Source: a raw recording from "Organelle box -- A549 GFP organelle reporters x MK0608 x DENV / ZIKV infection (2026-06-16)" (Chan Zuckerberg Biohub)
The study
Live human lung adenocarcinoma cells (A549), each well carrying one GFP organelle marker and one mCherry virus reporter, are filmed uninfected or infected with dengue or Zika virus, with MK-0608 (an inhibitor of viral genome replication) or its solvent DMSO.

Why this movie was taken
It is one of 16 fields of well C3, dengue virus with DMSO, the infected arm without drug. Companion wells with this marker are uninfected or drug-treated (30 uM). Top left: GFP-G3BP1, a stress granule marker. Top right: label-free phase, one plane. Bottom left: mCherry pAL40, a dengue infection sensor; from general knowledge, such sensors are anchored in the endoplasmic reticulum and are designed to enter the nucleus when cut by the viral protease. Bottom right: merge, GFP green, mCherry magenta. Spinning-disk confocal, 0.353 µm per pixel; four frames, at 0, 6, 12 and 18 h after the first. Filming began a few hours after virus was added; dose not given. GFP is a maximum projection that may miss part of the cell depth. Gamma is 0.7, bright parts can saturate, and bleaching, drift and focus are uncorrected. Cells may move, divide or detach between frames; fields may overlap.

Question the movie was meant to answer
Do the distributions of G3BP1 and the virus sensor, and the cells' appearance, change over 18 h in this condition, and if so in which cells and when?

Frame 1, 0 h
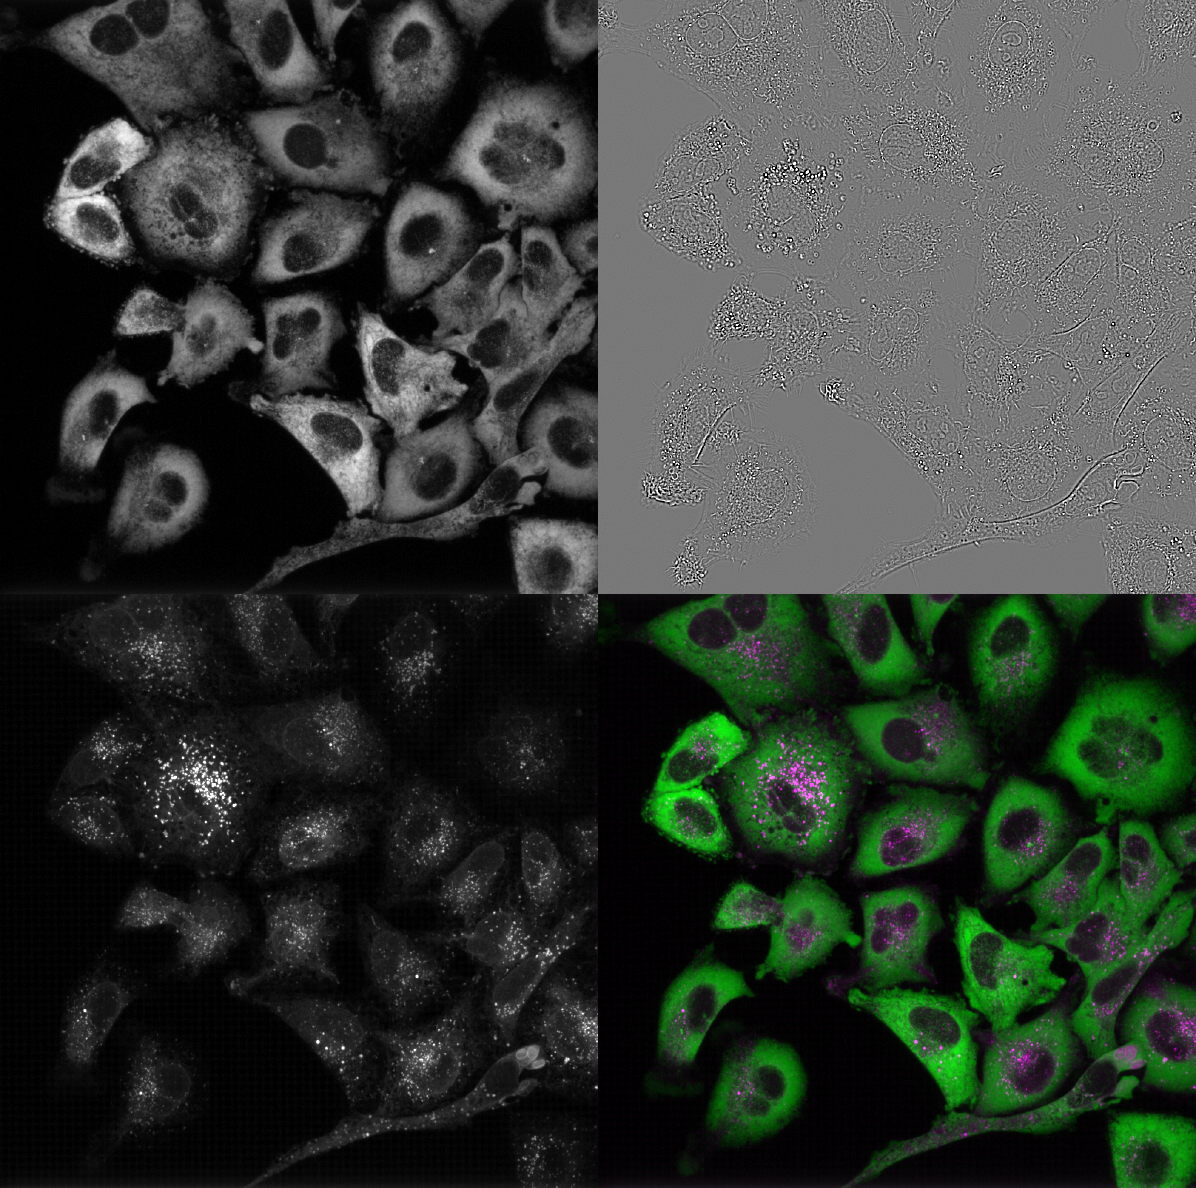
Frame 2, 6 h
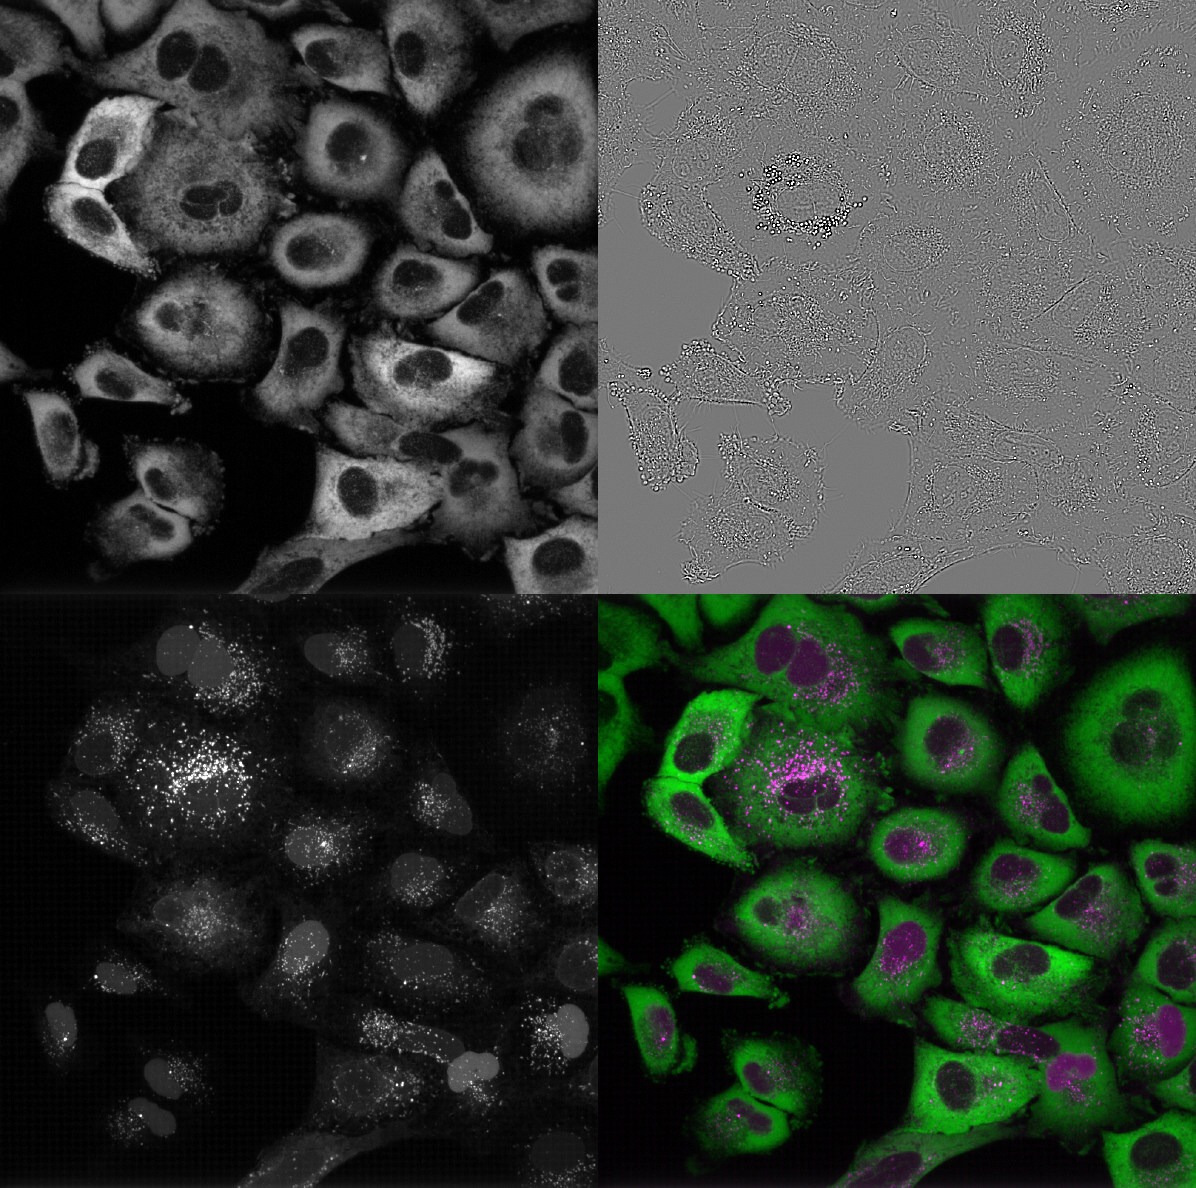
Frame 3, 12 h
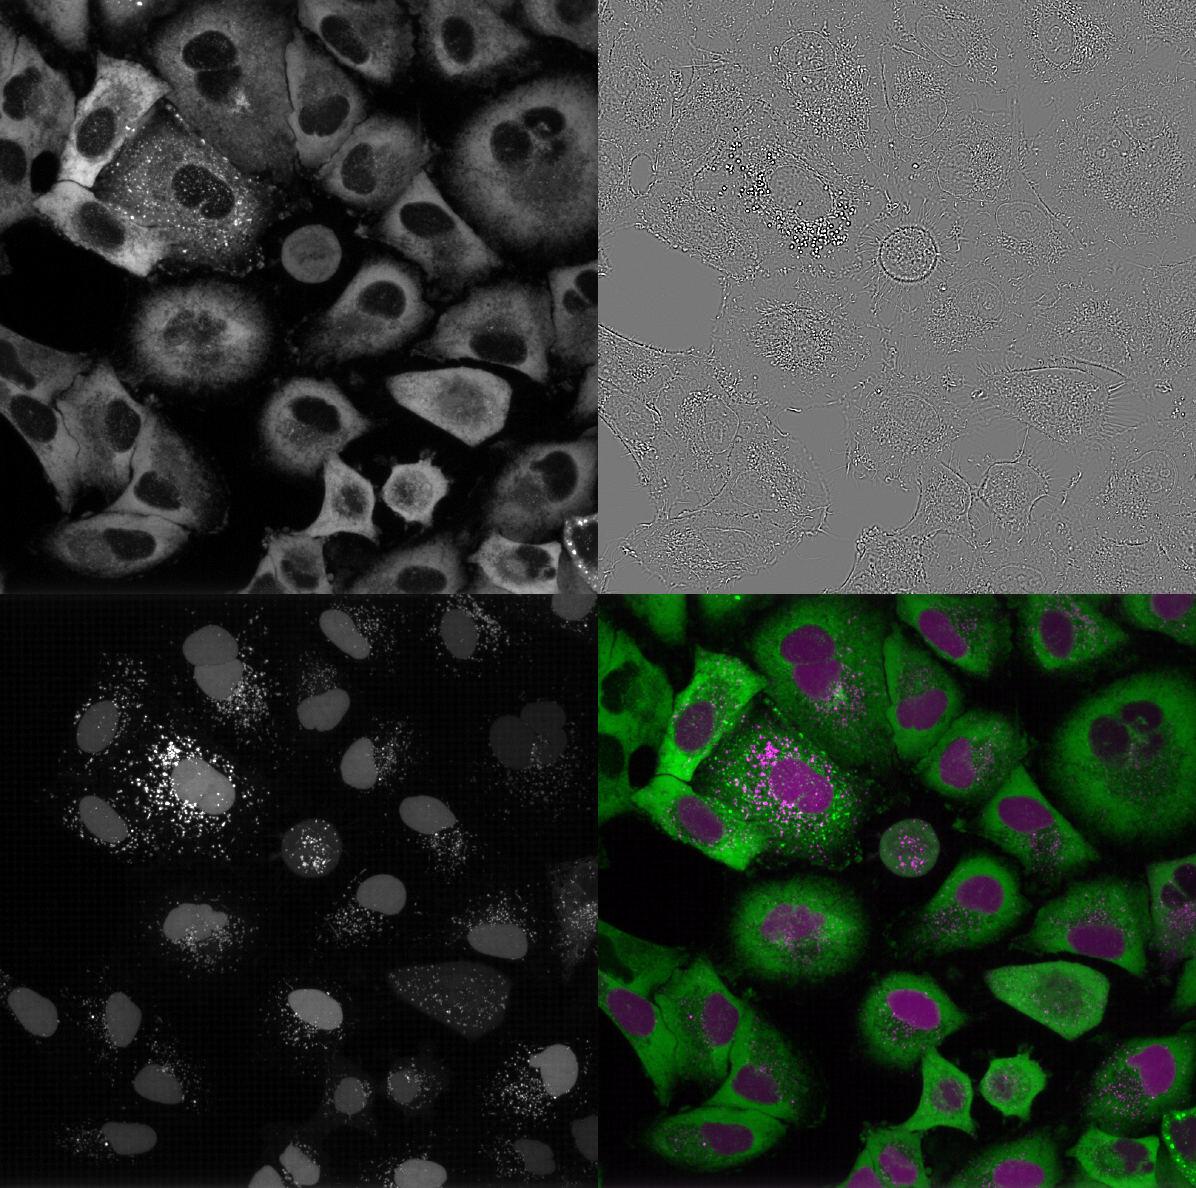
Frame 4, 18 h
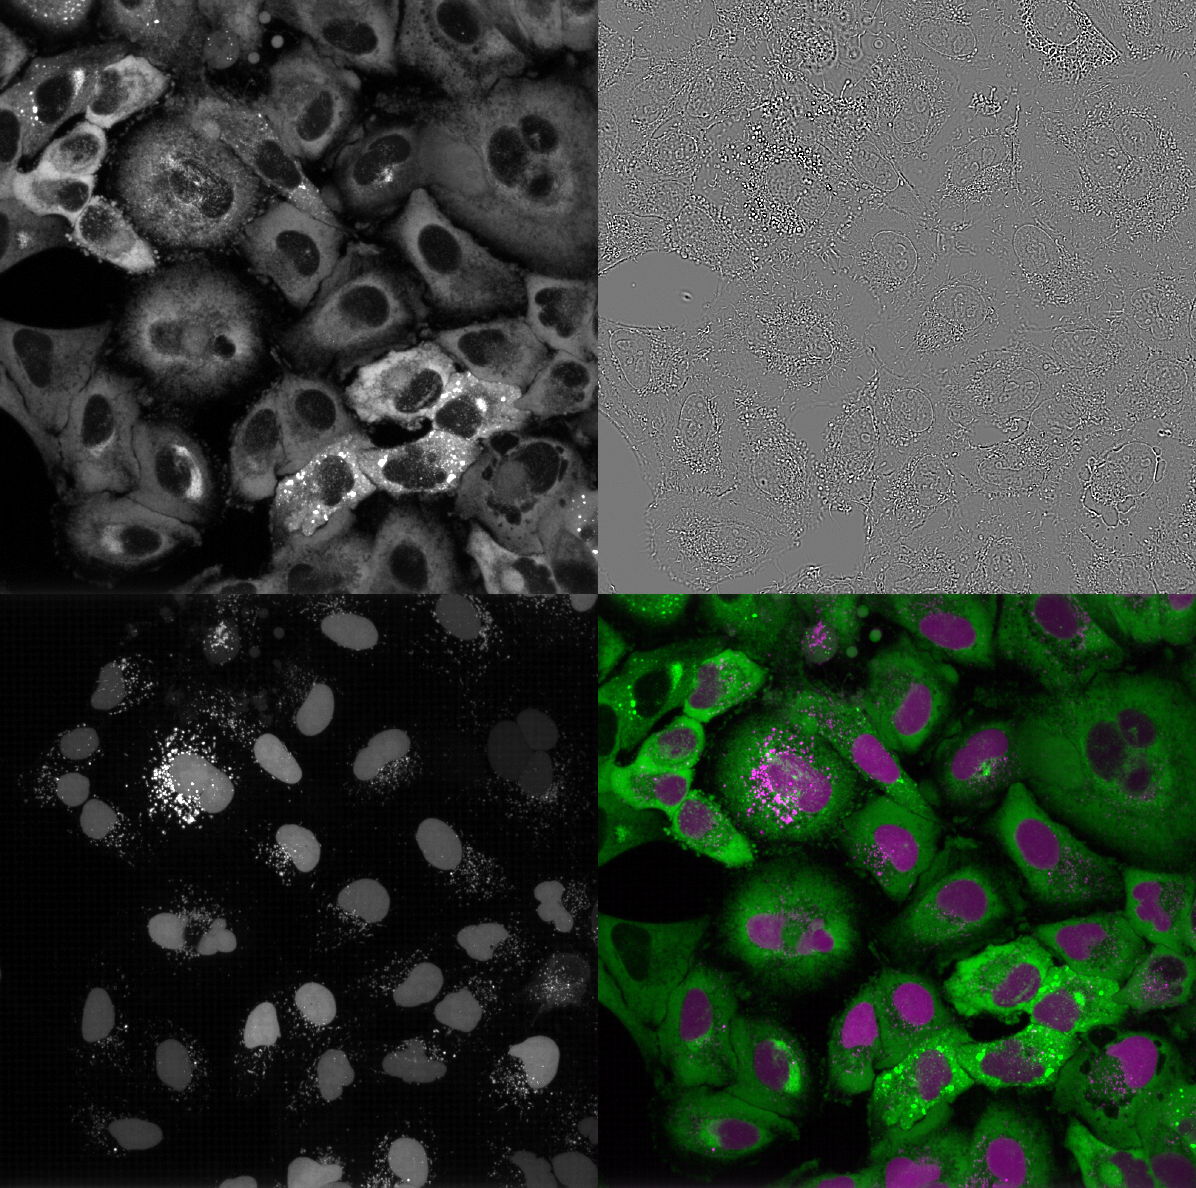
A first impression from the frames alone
Granule-positive cells cluster within recently divided families, yet probable sisters differ. At 18 h three of these four cells carry many bright foci and one stays mostly smooth. The upper two probably come from the polygonal cell seen at 12 h, and the lower two from the small, spiky, compact pair seen at 12 h. Inherited G3BP1 level, recent mitotic exit, local density or a signal between neighbours could all favour condensation. The discordant probable sisters imply that a further threshold or a difference in viral load decides the outcome. Lineage is inferred across 6 h gaps.

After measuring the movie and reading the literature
Probable sister cells differ in granules after dengue
In one dengue-infected field, four neighbouring cells that probably come from two recent divisions include three full of stress-granule-like spots and one without, so one of two probable sister pairs differs; whether such spots generally run in families could not be tested.

What could not be tested comes first. The claim that granule-positive cells cluster in families needs dense lineage tracking and reliable granule scoring across many families. With four frames six hours apart, neither exists. Only one group was examined, and no cause was tested.

What is seen is clear. At 18 h, 3 of 4 touching G3BP1-rich cells carry many bright cytoplasmic foci and one is smooth. About 7-8% of the cytoplasm exceeds twice the cell's own median in the three, against 0.03% in the smooth one. A looser count did not separate the upper two cells (11 each), but by eye those in the smooth cell are edge and texture. Bleed-through is unlikely, as the channels do not correlate positively. The GFP panel is a maximum projection that may miss depth, so hidden granules in the smooth cell cannot be excluded; display saturation affects only the foci.

The lineage is inferred but well supported. The polygonal cell at 12 h appears mitotic: G3BP1 fills the nuclear region, the sensor is spread through the cell, and phase shows no nucleus. The small pair has small nuclei, partly cytoplasmic sensor and a narrow bridge. Thus 1 of 2 probable sister pairs is discordant.

The discordant sisters match in median G3BP1 (0.390 vs 0.382) and nuclear sensor (0.174 vs 0.177), though not in outlined area or total GFP. The concordant pair differs more in sensor (0.124 vs 0.171). Neither measure tracks the outcome. Different onset times or viral loads would suffice; neither was measured.

The clustering evidence is weak both ways. The main field gave 7 adjacent positive pairs against 2.4 expected (p=0.007), but 4 lie in this quartet, 2 of them counting the smooth cell, and the other 3 involve cells smooth by eye. Without the quartet, at a stricter threshold, no excess remained (p=0.43). Three other dengue fields showed no significant excess, although granular cells can be seen near each other in one. High G3BP1 was associated with granules in the main field (3 of 6 vs 3 of 29) but not in the others (3 of 29 vs 15 of 175).

Granular cells were seen in all four dengue/DMSO fields and one drug-treated field, and none by eye in one uninfected field; the automated score was less decisive. The nearest opened study films G3BP1 granules with other viruses (PMC13497286); dengue is reported to suppress granules (PMC5225315). What is left as new is a single probable discordant pair. Filming every ten minutes beyond 18 h would decide.

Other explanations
(1) High inherited G3BP1-GFP lowers the threshold (0.3 as a contributor). For: outside the quartet, 3 of 6 brightest cells vs 3 of 29 others are positive in the main field, and all three granular quartet cells are bright. Against: 3 of 29 brightest vs 15 of 175 others in the three other dengue fields; bright cells in C3_0 look smooth; the smooth sister has the same median GFP.

(2) Recent mitotic exit (0.15). For: all four are probably newborn. Against: granular cells with no seen division. No test of granules against time since division was possible at 6 h spacing.

(3) Signal between neighbours (0.05). Against: one touching member is smooth. No perturbation or dense tracking exists.

(4) Different onset or dissolution time explains the discordance (0.4). Untestable: four frames, ending at 18 h.

(5) Different viral load (0.25). Untested: viral RNA was not imaged; nuclear sensor is equal in the discordant pair and differs (0.124 vs 0.171) in the concordant pair, so it does not track the outcome here.

(6) Cells unrelated (0.15). Against: mitotic and post-mitotic morphology.

(7) Projection: granules in the smooth sister lie outside the projected depth (0.05-0.1). Its nucleus and cytoplasm are in view, but this cannot be excluded.

(8) Virus-independent condensation of overexpressed G3BP1 (0.15). Against: no granular cell obvious by eye in one uninfected field. For: the automated score separates conditions poorly (see tried and rejected).

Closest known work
Nearest opened: PMC13497286 (passages): GFP-tagged G3BP1 filmed every 10 min for about 22 h in MHV- or SFV-infected cells, mean granules per cell. Same assay; different viruses, and no sister comparison in the passages read.

PMC5225315 (abstract-level passages): dengue and Zika suppress stress granule formation and eIF2alpha phosphorylation. Same virus; no lineage in the passages read.

PMC3509664 (review passages): PKR and stress granules; its reference list cites Ruggieri 2012, 'Dynamic oscillation of translation and stress granule formation mark the cellular response to virus infection'. Original not opened; a lead only.

PMC6039982 (abstract only): A549 pedigree correlations under a toxin; no virus or granules.

PMC4823927 opened, no match for stress granule or G3BP.

Left as new: one probable sister pair, discordant for granules under dengue. That is an anecdote.

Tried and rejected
First detector (difference of Gaussians) flagged edges: 15 of 75 uninfected cells positive, so its p-values, including p=0.0048 for clustering in the main field, were discarded. One blob script failed. The working blob detector gave, at 4 or more blobs, 12/39 in the main field, 6/60 in C3_11, 8/80 in C3_7, 20/64 in C3_0, 5/74 in the drug field and 3/74 uninfected. It still counts edges, and total blobs per frame overlap between uninfected (126) and C3_11 (136) at 18 h, so infection specificity rests mainly on looking. Nuclear sensor did not separate positive from negative cells in the main field (0.174 vs 0.174) and pointed in different directions elsewhere. Whole-field measures showed no obvious splice or repeat. Not done: blinded hand scoring, permutation at matched thresholds, scoring of other sister pairs. D3_15, both B3 fields and A3_7 were not opened.

